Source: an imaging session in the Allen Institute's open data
# Deep visual cortex fires between the pictures too

A mouse watches a photograph flash on and off, and one might expect the excitatory cells of its primary visual cortex to fire with the picture and rest between. In this patch of deep cortex, little more than half of the active cells do that. The rest, 23 of 54, fire mostly in the grey gaps, 11 of them with a clear preference for that time. The 23 produce about half of all the calcium transients. As a group they go quiet when a picture appears and fire after it has gone, most cells favouring particular pictures.

When a picture is skipped, these cells look at first as if they signal surprise, or hold the picture in memory. Neither reading holds up well. Meanwhile the picture-driven cells prove to depend heavily on the body. Their responses triple during a slow shuffle of the feet, and a shift of gaze changes which of them fire. When the mouse pauses, the flashes often set the surrounding tissue ringing at 4 Hz.

## The cells and the experiment

The recording comes from one female mouse, about five months old, whose excitatory neurons made the calcium indicator GCaMP6f. A two-photon microscope imaged one plane 375 µm deep, 31 times a second for 75 minutes. This depth is nominally upper layer 5, whose pyramidal cells send cortical output to other areas and to subcortical targets. Of 74 outlined cells, five were possible duplicates, which leaves 69. The glow of the surrounding axons and dendrites, called neuropil, was subtracted from each cell. It also serves here as a measure of summed local activity.

For an hour, one of eight natural pictures appeared for 0.25 s, followed by 0.5 s of grey, over and over. The mouse earned water by licking when the picture changed. Occasionally a flash was omitted, 172 times in all. Five minutes of plain grey came before and after the task, and the session ended with ten showings of a 30-second film. The mouse had been trained on other pictures and had seen this set in five earlier sessions. It performed poorly, licking for 58 of 183 changes (32%) and 3 of 26 sham changes, and it cut short 526 of 740 trials by licking too early.

Activity was sparse. The median cell produced 0.9 transients per minute, a transient being an abrupt calcium rise that probably marks a burst of spikes. A typical one raised fluorescence by 30%, and the largest 1% exceeded 130%. On average, only 1.1 of the 69 cells fired in each cycle of picture and gap, and in 40% of cycles none did. Thirteen cells supplied half of all transients. Single spikes were probably mostly missed, so "firing" below means these larger events.

## Two groups of cells take turns

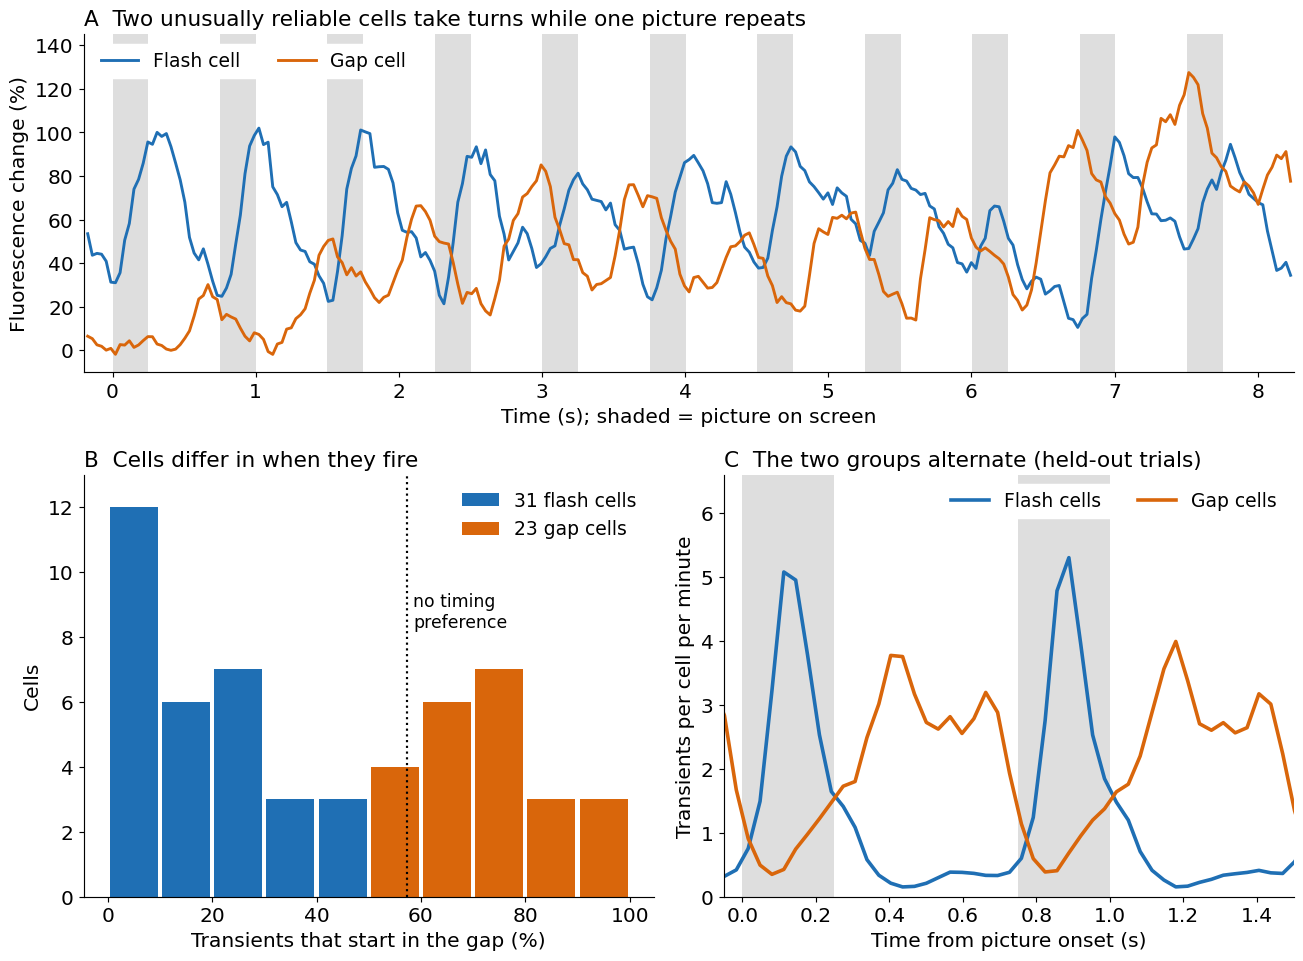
Fifty-four cells fired at least 20 times in the task, enough to judge their timing (panel B). Thirty-one "flash cells" began most of their transients during the picture or just after it. For their best picture, the median onset was 0.16 s. Twenty-three "gap cells" began most of theirs from 0.1 s after the picture vanished until the next one arrived. Their median onset was 0.46 s, about a fifth of a second into the grey. Gap cells produced 52% of all transients in the task, and flash cells 44%.

Timing was a stable trait: 51 of the 54 cells fell in the same group in two separate halves of the trials. The division did not come from the neuropil subtraction, since 52 kept their group without it. It also remained when the mouse was neither moving nor licking. The groups are nevertheless two ends of a range. Counted this way, the gap takes up 57% of the cycle, so a cell with no timing preference would be a gap cell. Eleven gap cells were individually biased towards the gap beyond chance, whereas 29 flash cells were biased towards the picture.

The groups were intermingled in the tissue, but they differed in other ways. On the long grey screens, with no task at all, gap cells fired four times as often as flash cells: 2.1 against 0.5 transients per minute. Flash cells were choosier, giving a median 52% of their transients to one picture out of eight, against 37% for gap cells. They were also unreliable. The median flash cell answered only 5% of the flashes of its best picture, and the most dependable, shown in panel A, answered 67%.

One plausible reading is that flash cells rest far below threshold and need strong, well-matched input. Most gap cells would sit near threshold, where inhibition shapes their firing as much as excitation does.

## Pictures suppress the gap cells, then leave a selective echo

Between 50 and 200 ms after a picture appeared, gap cells fired 0.6 transients per minute, about 70% below their rate on the long grey screen. This is real suppression, because it takes them below their resting rate, and 17 of the 23 cells showed it. The dip came just as the flash cells peaked (panel C above).

What followed was more than recovery. On held-out trials, the average gap cell fired 7.3 transients per minute in the gap after its best picture. After the other seven pictures it fired 1.9, about its resting rate. Nineteen of the 23 cells distinguished the pictures by the transients they started in the gap. Since these were fresh onsets, they cannot be the fading glow of an earlier response.

Dip and echo did not always belong to the same cell. Only nine of the 23 clearly fell below their resting rate and then rose above it. The strongest gap responder, shown in panel A, never fired on the long grey screens at all.

The population carries the picture's identity through the whole cycle. A linear readout of all 69 cells named the picture correctly on 75% of held-out repeat flashes, where chance is 12.5%. At the very end of the gap it still scored 50%, although lingering calcium contributes to that figure. Running speed, pupil size, gaze and brain motion together scored 13%.

The likeliest mechanism has two parts. Each picture recruits broad local inhibition, which silences spontaneously active cells. Its disappearance is then a visual event in its own right, because every dark patch brightens and every bright patch darkens. A cell whose receptive field matches that reversal will respond selectively. Rebound from picture-specific inhibition would look similar. So would a delayed response to the picture's arrival, since every picture lasted the same time.

## An omitted picture lifts the suppression

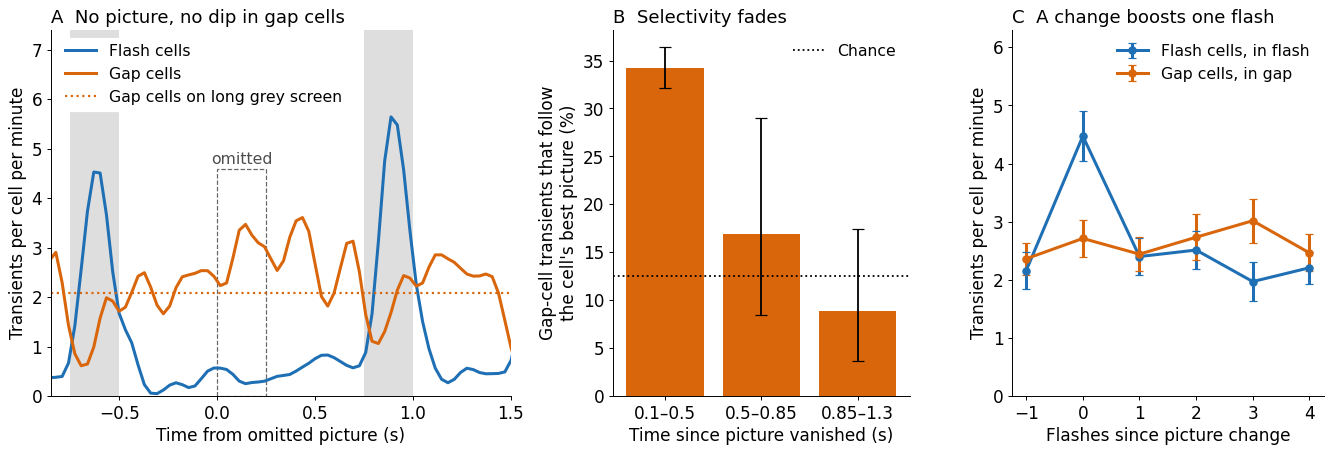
When a flash was omitted, 14 of the 69 cells ended the interval brighter than they ended an ordinary cycle. It is tempting to call this a prediction error. However, the cells that brightened most tended to be those most active on the long grey screens, where there was nothing to predict (rank correlation 0.58 across cells).

Gap cells simply carried on. They fired 2.8 transients per minute throughout the omission, no more than in an ordinary gap, and skipped their usual dip (panel A). This rate was somewhat above their resting 2.1, though not reliably so. Flash cells stayed at their resting 0.5. The missing dip also shows that the picture itself, not an internal clock, causes the suppression.

Nor did the gap cells hold on to the picture for long. In an ordinary gap, 34% of their transients followed the cell's best picture. As an omission stretched the grey, the share fell to 17% and then 9%, both indistinguishable from chance (panel B). One result points the other way: fluorescence still identified the previous picture 28% of the time more than a second after it vanished. Slowly clearing calcium could account for that, particularly as transients took longer to halve in gap cells than in flash cells (0.36 against 0.19 s). Omissions yielded only 138 gap-cell transients, so a weak memory remains possible.

In other work on this task, upper-layer VIP interneurons ramped up strongly when a familiar picture was omitted, though hardly for a new one, while excitatory cells there ramped only slightly (Garrett and colleagues, 2020). For these deep cells, release from suppression is enough to explain most of the rise.

## A change doubles the response, whether or not the mouse reports it

The first flash of a new picture drove flash cells at 4.5 transients per minute. Repeats of the same pictures, matched for preceding movement, drove them at 2.4. The boost was gone by the second flash (panel C). The neuropil response doubled as well, from 1.8% to 3.7%. The boost was not confined to a cell's favourite: responses rose 1.7-fold for the best picture and 2.3-fold for the others. Gap cells also fired more during the changed picture, 2.0 against 0.9 per minute on the flash before, but their firing in the following gap was unchanged.

The signal was still there when the mouse failed to act. Flash cells fired 3.6 transients per minute on hits and 4.8 on misses, while the neuropil leaned the other way, 4.0% against 3.4%. Neither difference is reliable. The population identified the new picture on 64% of hits and 67% of misses. The animal's many failures may therefore have arisen beyond these cells, in motivation or decision, although lucky guesses among the hits blunt the comparison.

Synapses that weaken with use and recover during rest would produce such a boost. In keeping with this, the flash after an omission also drew a larger response, 3.4 per minute. Modelling of this task has suggested that such adaptation can serve as the memory of the last picture, without persistent firing (Hu and colleagues, 2021). The short-lived selectivity of the gap cells fits that account.

## A slow shuffle triples the flash response

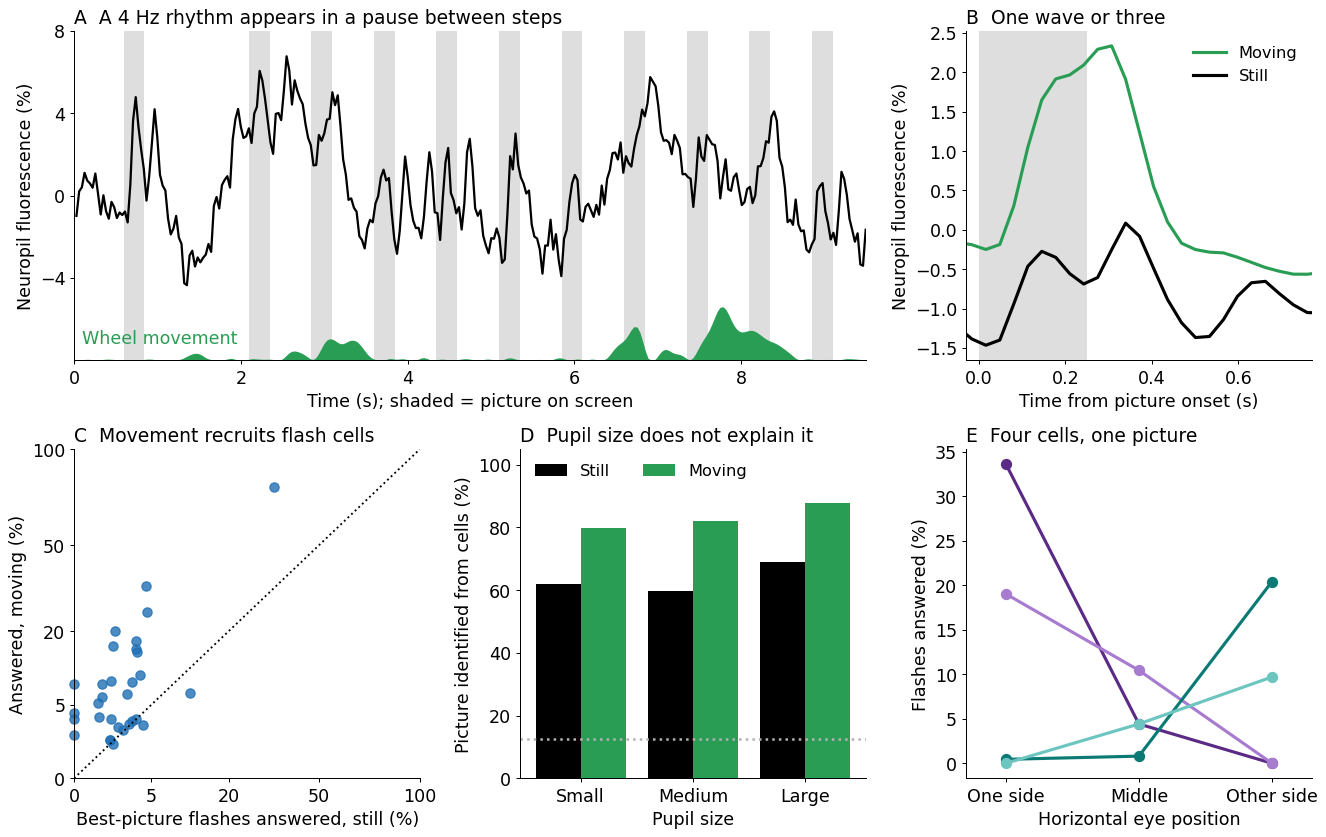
During the task the mouse seldom ran. It alternated every few seconds between standing still and short shuffles, typically at 4 cm/s and often begun with a lick. Even so, flash cells answered 10.5% of their best picture's flashes while it moved, and only 3.2% while it stood. Twenty-eight of the 31 cells changed in this direction (panel C). Gap cells changed less and inconsistently, with 13 of 23 increasing.

The picture could be read from the population on 85% of flashes during movement and on 62% during stillness. Pupil size, the usual index of arousal, did not explain this. An advantage of about 20 percentage points remained whether the pupil was small, medium or large (panel D). It also held in each quarter of the hour, at matched eye positions and away from licking.

Locomotion is known to raise visual gain, partly through interneurons that inhibit other interneurons (Fu and colleagues, 2014). A modest rise in drive would have a large effect on cells that seldom reach burst threshold, which may be why so little movement does so much here. The better signal did not bring better performance, however. The mouse responded to 32% of the changes that arrived while it was moving and 43% of those that arrived while it was still, a difference within chance.

## In the pauses, the tissue rings at 4 Hz

Stillness also changed the shape of the response. In the moving mouse, each picture raised one broad wave in the neuropil. In the still mouse it raised three small ones, peaking at 0.15, 0.34 and 0.66 s (panel B). The first two could be responses to the picture's arrival and departure. The third comes when nothing on the screen has changed for 0.4 s.

The ripples were visible in single trials (panel A). The task contained about 350 bouts of this rhythm, near 3.9 Hz and typically 1.1 s long. Opposite ends of the imaged field oscillated together (correlation 0.79), and sideways brain motion did not follow the rhythm (correlation below 0.07).

The rhythm needed both stillness and something to look at. It occupied 31% of still time during the task, 1.4% of moving time, and under 3% of still time on the grey screens. Some pictures provoked it far more than others, from 10% of still time for the weakest to 56% for the strongest.

Much of this was paced by the flashes, since each picture lasts exactly one 4 Hz cycle and each gap two. The ripples kept step with the pictures, and omitting a flash halved their prevalence. With each picture's average response set aside, the rhythm filled only 15% of still time. But similar bouts, near 3.7 Hz, filled a third of the 38 still seconds of the film, which has no flashes, so the circuit may favour this frequency itself.

Electrical recordings have described visually evoked 3–5 Hz oscillations that reduce responsiveness in mouse visual cortex (Einstein and colleagues, 2017), and related oscillations that emerge as stimuli become familiar (Kissinger and colleagues, 2018). This may be the same family of rhythm. A loop between cortex and thalamus is one guess at its source. Here it had no detectable cost beyond that of stillness: the picture was identified on 60% of flashes during the rhythm and on 61% of still flashes without it.

## Gaze picks the responders, and little else binds them

Part of the cells' apparent unreliability came from the eyes. In 26 of the 54 active cells, the response to the best picture depended on horizontal eye position, after allowing for running, pupil size and time in the session. On held-out trials, flash cells answered 12% of best-picture flashes with the eye in their favoured third of its range, and 5% in the opposite third.

Four cells that preferred the same picture show how sharp this can be (panel E). One answered 34% of flashes with the eye to one side, and none of 196 with the eye to the other. Another did the reverse, going from under 1% to 20%. Gaze had little effect while other pictures were showing, which argues against an optical artefact. Most likely, each eye movement slides a different part of the photograph onto each receptive field. The same picture on the screen is thus represented by partly different cells from moment to moment.

Beyond such shared influences, the cells were nearly independent, although subtracting the neuropil may also remove some real shared activity. Trial-to-trial fluctuations of well-separated pairs correlated at 0.03 on average, and the strongest population-wide pattern held only 5% of the variance, against 2.5% in shuffled data. Pairs that preferred the same picture correlated more than other pairs, 0.055 against 0.025. Allowing for behaviour and the common neuropil signal reduced these values to 0.015 and zero.

The strongest partnership joined two gap cells about 145 µm apart that favoured the same picture, with a correlation of 0.41, or 0.23 after those allowances. Such pairs may share input or be connected, but no large assembly appeared in this small sample.

## The film recruits a different cast

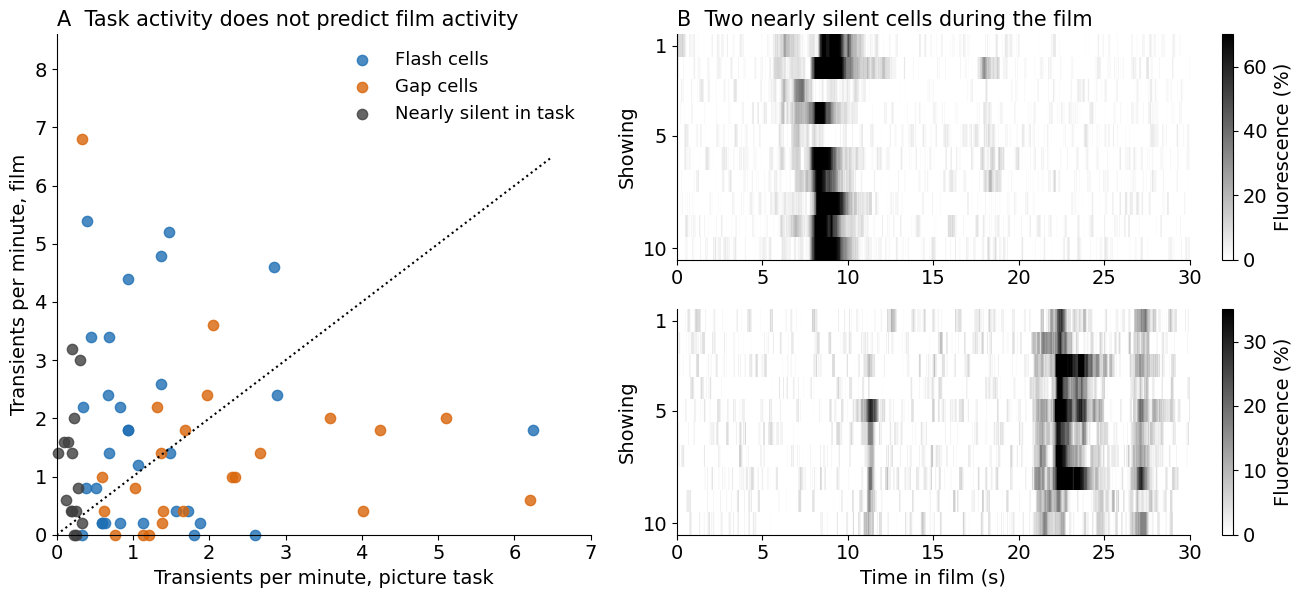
Fifteen cells were nearly silent in the task, averaging 0.2 transients per minute. They had already risen to 0.5 on the grey screen just before the film, and during the film they doubled that to 1.1. Some fired at the same moment in nearly every showing (panel B). Overall, 58 of the 69 cells followed the film more consistently than chance.

The population's mean rate barely changed, from 1.3 to 1.5 transients per minute, but different cells supplied it. A cell's rate in the task said almost nothing about its rate in the film (rank correlation 0.08; panel A). By comparison, five-minute stretches of the task typically predicted the rest of it at 0.76.

The mouse broke into a run 48 s into the film and then averaged 33 cm/s, so stimulus and state changed together. Running cannot be the whole explanation, though. During the first showing, with the mouse still motionless, the quiet cells produced 13 transients where their rate on the preceding grey screen predicted four. Some may need features, perhaps motion, that eight static pictures never supplied.

## What this patch of cortex suggests

In this one plane of one mouse, a repeated picture is represented twice. Normally quiet cells report its arrival, with a strength set by change, movement and gaze. A second group, mostly spontaneously active, fires selectively for about half a second after it has gone, and many of these cells are first suppressed. Inhibition is the likely link between the two, but no interneuron or membrane voltage was recorded, so that remains an inference. What the session does show is that counting only responses during the picture and just after it would miss nearly half of the transients these deep cells produced.

